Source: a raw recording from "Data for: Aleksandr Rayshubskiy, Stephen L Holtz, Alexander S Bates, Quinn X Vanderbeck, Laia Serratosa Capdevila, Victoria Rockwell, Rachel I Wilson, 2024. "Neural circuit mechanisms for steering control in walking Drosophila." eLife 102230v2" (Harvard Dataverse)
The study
The deposit holds 177 two-photon trials of the central complex from four experimental and four control flies. Labels suggest GCaMP6f in E-PG compass neurons, with puffs (presumably ATP) meant to activate P-EN1 neurons through the ATP-gated channel P2X2; all of this is inferred.

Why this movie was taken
It is one control trial, apparently carrying P2X2 without the P-EN1 driver, for comparison with flies that have it. The living fly was probably tethered on a ball; walking is not shown. Top: green is channel 1 (inferred GCaMP6f), magenta the red detector (source unknown). Bottom: green dF/F of the same field, black-red-yellow-white for 0 to 1.8, relative to each pixel's 20th percentile. 250 frames, 0.2421 s each, 0 to 60.5 s. Inferred puffs at 3.6, 15.1, 21.5, 28.7, 36.8, 44.8, 51.7 and 58.0 s; substance, dose and site are unrecorded. Each frame averages 3 volumes of 16 planes (nominal 4 µm step), so depths overlap. Smoothed, no motion correction: brain movement can change dF/F, and mottling in dim areas may be noise. Neuropil, orientation and pixel scale are not given.

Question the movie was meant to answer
In a control fly, does the green signal change over the trial, where, and is any change related in time to the puffs?

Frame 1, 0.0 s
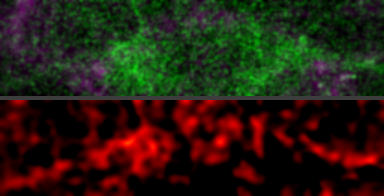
The system is the fly's heading circuit, viewed through what is probably GCaMP6f in E-PG compass neurons, whose fluorescence rises as calcium enters active cells. In other work, E-PG activity forms a "bump" around the ellipsoid body and is relayed to the protocerebral bridge. P-EN neurons there combine heading with turning signals and feed back onto neighbouring E-PGs, pushing the bump round as the fly turns. Puffed ATP, if that is what is delivered, would open P2X2 in P-EN1 cells and shift the bump artificially. This fly apparently lacks the driver, so its P-EN1 cells should not be directly excited, and the trial tests for effects of the puff itself and for spontaneous change.

The first inferred puff is still 3.6 s away, so this is unstimulated activity. The indicator fills two broad, brighter regions joined by dimmer neuropil. They are not equally active: the one lying below a fine strand has a patch of moderately raised dF/F, while its partner, though also bright in raw signal, sits mostly near its own baseline. Weaker patches lie between them and along the flank beyond the partner. This could be an ongoing compass bump, but one frame cannot separate that from noise, brain displacement or overlapping depths, and the neuropil is unidentified.

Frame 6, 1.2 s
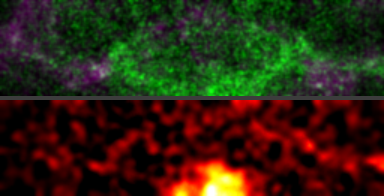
Calcium probably rises in a group of E-PG processes midway between the two bright regions. It cannot be a puff response, because the first inferred puff is still 2.4 s away. The moderately active patch below the fine strand fades by about 0.5 s, as a new focus appears at the cut-off lower margin and climbs through 1.2 s to near the top of the dF/F scale. Raw GCaMP6f brightens there too, linking the regions into a continuous arc. That shape would fit part of the ellipsoid body ring, though the neuropil is still unconfirmed.

If so, the compass bump may have moved to a neighbouring sector, perhaps as the fly turned. The old patch dims while the new one grows, without a clear sliding intermediate. Brain movement is a serious alternative: the strand and the outlying red-detector tissue also change, and tissue entering at the border would inflate dF/F. However, the red-detector landmarks flanking the arc stay nearly in place, which argues against a large sideways shift but not a change in depth.

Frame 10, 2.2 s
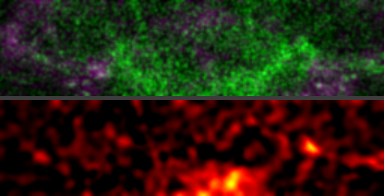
The same E-PG processes probably stay active, but less strongly, and this is still spontaneous because the first inferred puff is 1.4 s away. Their calcium signal drops mainly between 1.2 and 1.7 s, from near the top of the dF/F scale to a middling level, then holds there with flicker through 2.2 s. Raw GCaMP6f also dims midway along the arc. GCaMP6f decays within a few hundred milliseconds in other neurons, so the remaining signal suggests continued, weaker firing rather than the tail of a single burst.

The focus stays between the two bright regions, with no convincing travel along the arc. If it is the compass bump, the represented heading is roughly stable. In other work bump amplitude increases with movement, so the fly may have slowed, though walking is not shown. Persistence in one place argues against a momentary jolt, but a slow depth shift at the cut-off margin could still contribute. A small spot on one bright region's outer shoulder at 2.2 s is too brief to count as a second bump.

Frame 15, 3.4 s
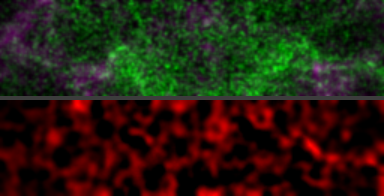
The spontaneous rise in E-PG calcium is ending, and it probably shifts along the arc as it fades. By 2.4 s the active zone widens from the middle of the arc toward the bright region below the fine strand. By 2.7 s the middle has dropped sharply, leaving a weaker focus on the strand side. That remnant thins through 2.9 and 3.2 s, and by 3.4 s no patch stands above the mottling, while raw GCaMP6f again shows two bright regions with a dim gap.

A broad intermediate followed by a displaced focus fits a compass bump moving back toward the sector active at the start, perhaps during a turn. It may then have weakened or passed beyond the cut-off margin; a dF/F map without a patch does not prove silence. The strand sharpens and blurs between frames, so depth movement could contribute. The first inferred puff is still 0.2 s away, so large changes in this fly need no puff.

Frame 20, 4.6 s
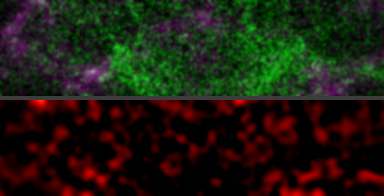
The E-PG population shows no visible calcium response in the first second after the inferred 3.6 s puff. From 3.6 to 4.6 s no dF/F patch grows and persists above the mottling, and raw GCaMP6f keeps its two bright regions with a dim gap. The middle of the arc, so active at 1.2 s, sits near or below its baseline by 4.4 to 4.6 s. Streaks on the outer shoulder of one bright region come and go, as they did before the puff, so edge movement or noise explains them better than firing.

This is what a fly without P2X2 in P-EN1 should show if ATP was delivered, but it is a weak test. The bump had already faded or left the visible sector, so a shift could go unseen, and delivery is unconfirmed. The red-detector landmarks stay roughly in place, so the puff caused no obvious large sideways tissue jolt.

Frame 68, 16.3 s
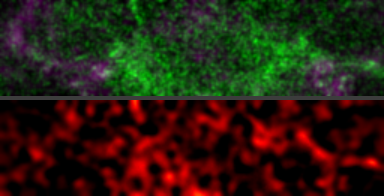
The E-PG population carries two spontaneous activity waves in this stretch, and the first gives a clear view of travel along the arc. At 6.8 s calcium rises in strand-side processes, by 7.3 s activity is strongest in the middle, and by 7.8 s it lies past the middle toward the partner. The partner's inner edge and shoulder light up at 8.5 s and weaker upper partner-side neuropil at about 9 s, while the strand side falls to baseline. That order fits a compass bump sweeping through neighbouring sectors, probably as the fly turned. It starts about 3 s after the only puff so far and over 6 s before the next, so no puff readily explains it.

The second wave is the strongest rise so far and also begins before a puff. Processes between the middle and the partner switch on at 13.9 to 14.1 s, without a strand-side lead, and activity reaches the partner's shoulder by 14.6 s. Calcium peaks near 14.3 s and is already declining at 15.1 s, the inferred puff time; it is much weaker by 15.8 s and gone by 16.3 s. A fall that starts before the puff is not readily a puff effect, though the puff might have hastened it. A weak strand-side rise at 16.0 to 16.5 s is too faint to show whether the bump went there.

The red-detector tissue beside the arc neither moves nor dims with these waves, which favours calcium over tissue displacement.

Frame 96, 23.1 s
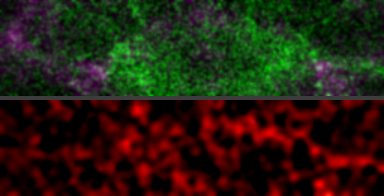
The E-PG population fires another strong, probably spontaneous burst, which ends before the 21.5 s puff. Calcium climbs abruptly between 19.0 and 19.7 s, saturating the dF/F scale at the cut-off margin between the middle of the arc and the partner. By 20.2 s activity extends farther along the partner's inner edge to its shoulder, then it weakens by 20.9 s and is gone at 21.4 s. Neighbouring strand-side processes sit near baseline at the peak, as expected if one bump dominates through the inhibition described in other work. The red-detector landmarks hold roughly in place, though depth movement could still add to the signal.

After the puff, from 21.9 to 23.1 s, no patch persists above the mottling, so there is again no visible activation, though the bump may lie outside the field. Because this burst decayed without a puff, the fall around 15.1 s was more likely coincidence than a puff effect. The return to much the same sector suggests a recurring heading, if this is the compass.

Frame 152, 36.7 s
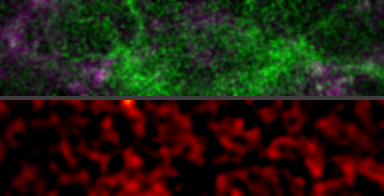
The E-PG population probably moves its activity bump back and forth along the arc. Activity past the middle rises at 23.8 s and peaks at 24.8 s. By 25.3 s it spreads back across the middle, and by 25.8 s the focus lies in the strand-side region, with the burst sector back at baseline. That region stays raised until about 28.2 s. Activity then returns past the middle, peaks at 29.2 s, and retreats through the middle to the strand side between 30.1 and 30.6 s. These intermediates fit a bump sliding away from the partner and back, as if the fly turned one way and then the other, though walking is not shown.

The strand side is still modestly raised at 33.3 s. At 34.0 to 34.3 s the middle fires strongly, by 34.5 s processes past it lead, and by 35.0 s the focus has reached the partner side while strand-side processes are at baseline. A thin process running from the partner's shoulder away from the arc also lights up. Active E-PGs fill their neurites with calcium, so this may be their outgoing tract, possibly toward the gall, which E-PGs also supply [PMC5440168].

The 28.7 s puff falls inside a rise already visible at 28.4 s, so it probably did not start it, and the forward sweep at 34 s comes over 5 s later. Activity has collapsed by 36.2 s and is gone at 36.7 s, just before the 36.8 s puff.

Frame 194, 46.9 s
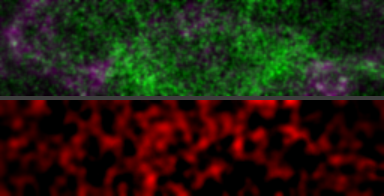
The E-PG population keeps cycling its activity between the strand side and the partner side, which strengthens the case for a compass bump revisiting the same sectors. After the 36.8 s puff it is quiet for about a second. Then processes past the middle rise at about 38.1 s and peak at 38.9 s, with the partner's shoulder active to 39.6 s. By 40.3 s the strand-side region is raised instead, and it stays mildly active until 42.8 s. Its route there is unclear, because the middle and upper partner-side neuropil are both weakly active in between.

At 43.0 s a broad, weak band spans the margin from the strand side past the middle, and by 43.5 s it has become a saturating focus between the middle and the partner, with strand-side processes at baseline. That intermediate fits a fast slide along the arc better than a jump. The focus is still strong at 44.2 s but has fallen to about a third of its peak by 44.7 s, just before the 44.8 s puff. Because GCaMP6f lags firing, the drive probably fell earlier still.

From 45.2 to 46.9 s a faint remnant near the middle and strand side fades into the mottling, so this puff produces no visible activation. The burst 1.3 s after the 36.8 s puff is late for a direct response and matches bursts that arose without one.

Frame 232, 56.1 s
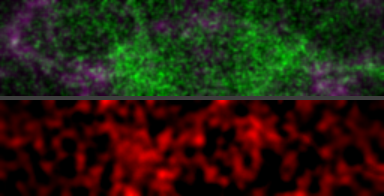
The E-PG population fires two more bursts in the familiar sector, the first well away from a puff. Weak strand-side signal at 47.7 s is followed by a band across the margin at 48.1 s and a strong focus past the middle at 48.4 to 49.3 s, over 3 s after the 44.8 s puff and over 2 s before the next. It fades by about 50 s, leaving only diffuse signal, including a weak band in the upper partner-side neuropil by 51.5 s.

The second burst becomes clear past the middle at 52.7 s, about 1 s after the 51.7 s puff, and saturates the dF/F scale by 53.2 s. A small strand-side spot at 52.0 s lasts one frame, coincides with a sideways image shift and is too weak to mark an earlier start. Earlier bursts with the same course had no consistent puff timing, so coincidence is likely, though one trial cannot exclude a nonspecific effect.

This time activity leaves on the partner side: the focus spreads toward the partner at 53.9 s and upper partner-side neuropil lights up by 54.4 to 54.7 s, as expected if a bump keeps going the same way round. From 54.9 to 55.6 s weaker patches persist there and on the strand side while the margin between is near baseline. Two foci fit a single bump poorly, so overlapping depths may contribute. By 56.1 s both have largely faded.

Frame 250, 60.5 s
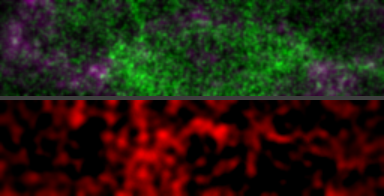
The E-PG population fires one more burst in the familiar sector, and it starts before the last puff. At 56.9 s a small focus appears at the cut-off margin between the middle of the arc and the partner; by 57.6 s it saturates the dF/F scale and raw GCaMP6f brightens there. By 58.3 s, just after the 58.0 s puff, only a faint band remains along the margin. From 59.0 to 60.5 s there is at most weak, diffuse signal, mainly strand-side at the end, so again no strong activation follows.

The thin process beyond the partner flickers at 58.3 and 59.8 s without a burst, but the image shifts sideways in those frames and moves the process across its own dim surroundings. This flicker therefore says nothing about when its axons fire.

Across the trial E-PG calcium clearly changes, mostly in this sector, with strand-side activity alternating with it, and without a repeatable post-puff rise. Several puffs arrive as a burst is ending, but this happens no more often than chance would readily produce at this burst rate. The variation is best read as the compass circuit's own activity, probably driven by turning, though walking is not shown.

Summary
In other work, E-PG compass neurons carry a heading bump of activity around the ellipsoid body, and P-EN inputs push it round as the fly turns [PMC5440168]. Without the P-EN1 driver, this fly should show only its own circuit dynamics plus any nonspecific puff effect. The sector between the middle of the arc and the partner region shows 12 separate calcium bursts, 1.2 to 1.9 s wide at half height, centred near 1.8, 8, 15, 20, 24.5, 29, 35, 39, 44, 49, 53.5 and 57.5 s. Strand-side activity alternates with them. The focus slides from the strand side through the middle toward the partner near 7 to 8.5, 34 and 43 s, and slides back toward the strand side near 2.5, 25.5 and 30.3 s. At about 9 and 54.5 s it instead seems to continue onto the upper partner side. A bump that swings back and forth, and sometimes carries on round the ring, probably explains this. The sideways image shifts do not follow the bursts, and the red-detector tissue beside the arc hardly changes with them, so movement is an unlikely cause, though small depth changes cannot be excluded.

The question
Partly answered. The green signal clearly changes, mainly between the middle of the arc and the partner, and less strongly on the strand side. The first burst precedes every puff. Next-burst onsets follow puffs by about 3.7, 4, 2, 0, 1.5, 3.5 and 1 s, with none by 2.5 s after the last, so no fixed response is evident. The burst near 28.7 s is already rising before the puff, and the one after the 51.7 s puff becomes clear about 1 s later. Three burst onsets fall within 2.5 s after a puff and about four are expected by chance; six bursts peak within 2.5 s before one, also compatible with chance. Another control trial of this fly has 11 similar bursts, with lags from 0.3 to 5.6 s. In one trial of a fly with the driver, activity rises in one ring region within about half a second of two of its three puffs. That shows what a response might look like, but three puffs cannot establish it. Subtle shifts of the bump, and unconfirmed delivery and puff times, remain.

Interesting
1. The bursts recur fairly regularly, on average every 5 s (range about 4 to 7 s), with the longest intervals early. The same fly's other trial repeats this at 4 to 6.5 s. It could mean repeated turns or a moving visual scene. The sideways image jitter is faster, about every 1.8 s, so it is not the source. Ball rotation and scene position would separate the neural explanations.

2. The bump seems to reverse. After the bursts at 24.8 and 29.2 s, activity passes back through the middle to the strand side and stays there for 2 to 3 s before returning by the same route. I am fairly confident of these reversals, and less so of complete circuits, because the margin hides much of the arc. Imaging the whole ring and tracking bump phase against turning would test it.

3. The thin process beyond the partner's shoulder brightens with partner-side activity, most clearly at 35 s, even after allowing for image shifts. Its flickers between bursts mostly follow those shifts. It may be an E-PG tract toward the gall, with moderate confidence that it is active and low confidence in its identity. Tracing it in an anatomical stack would help.

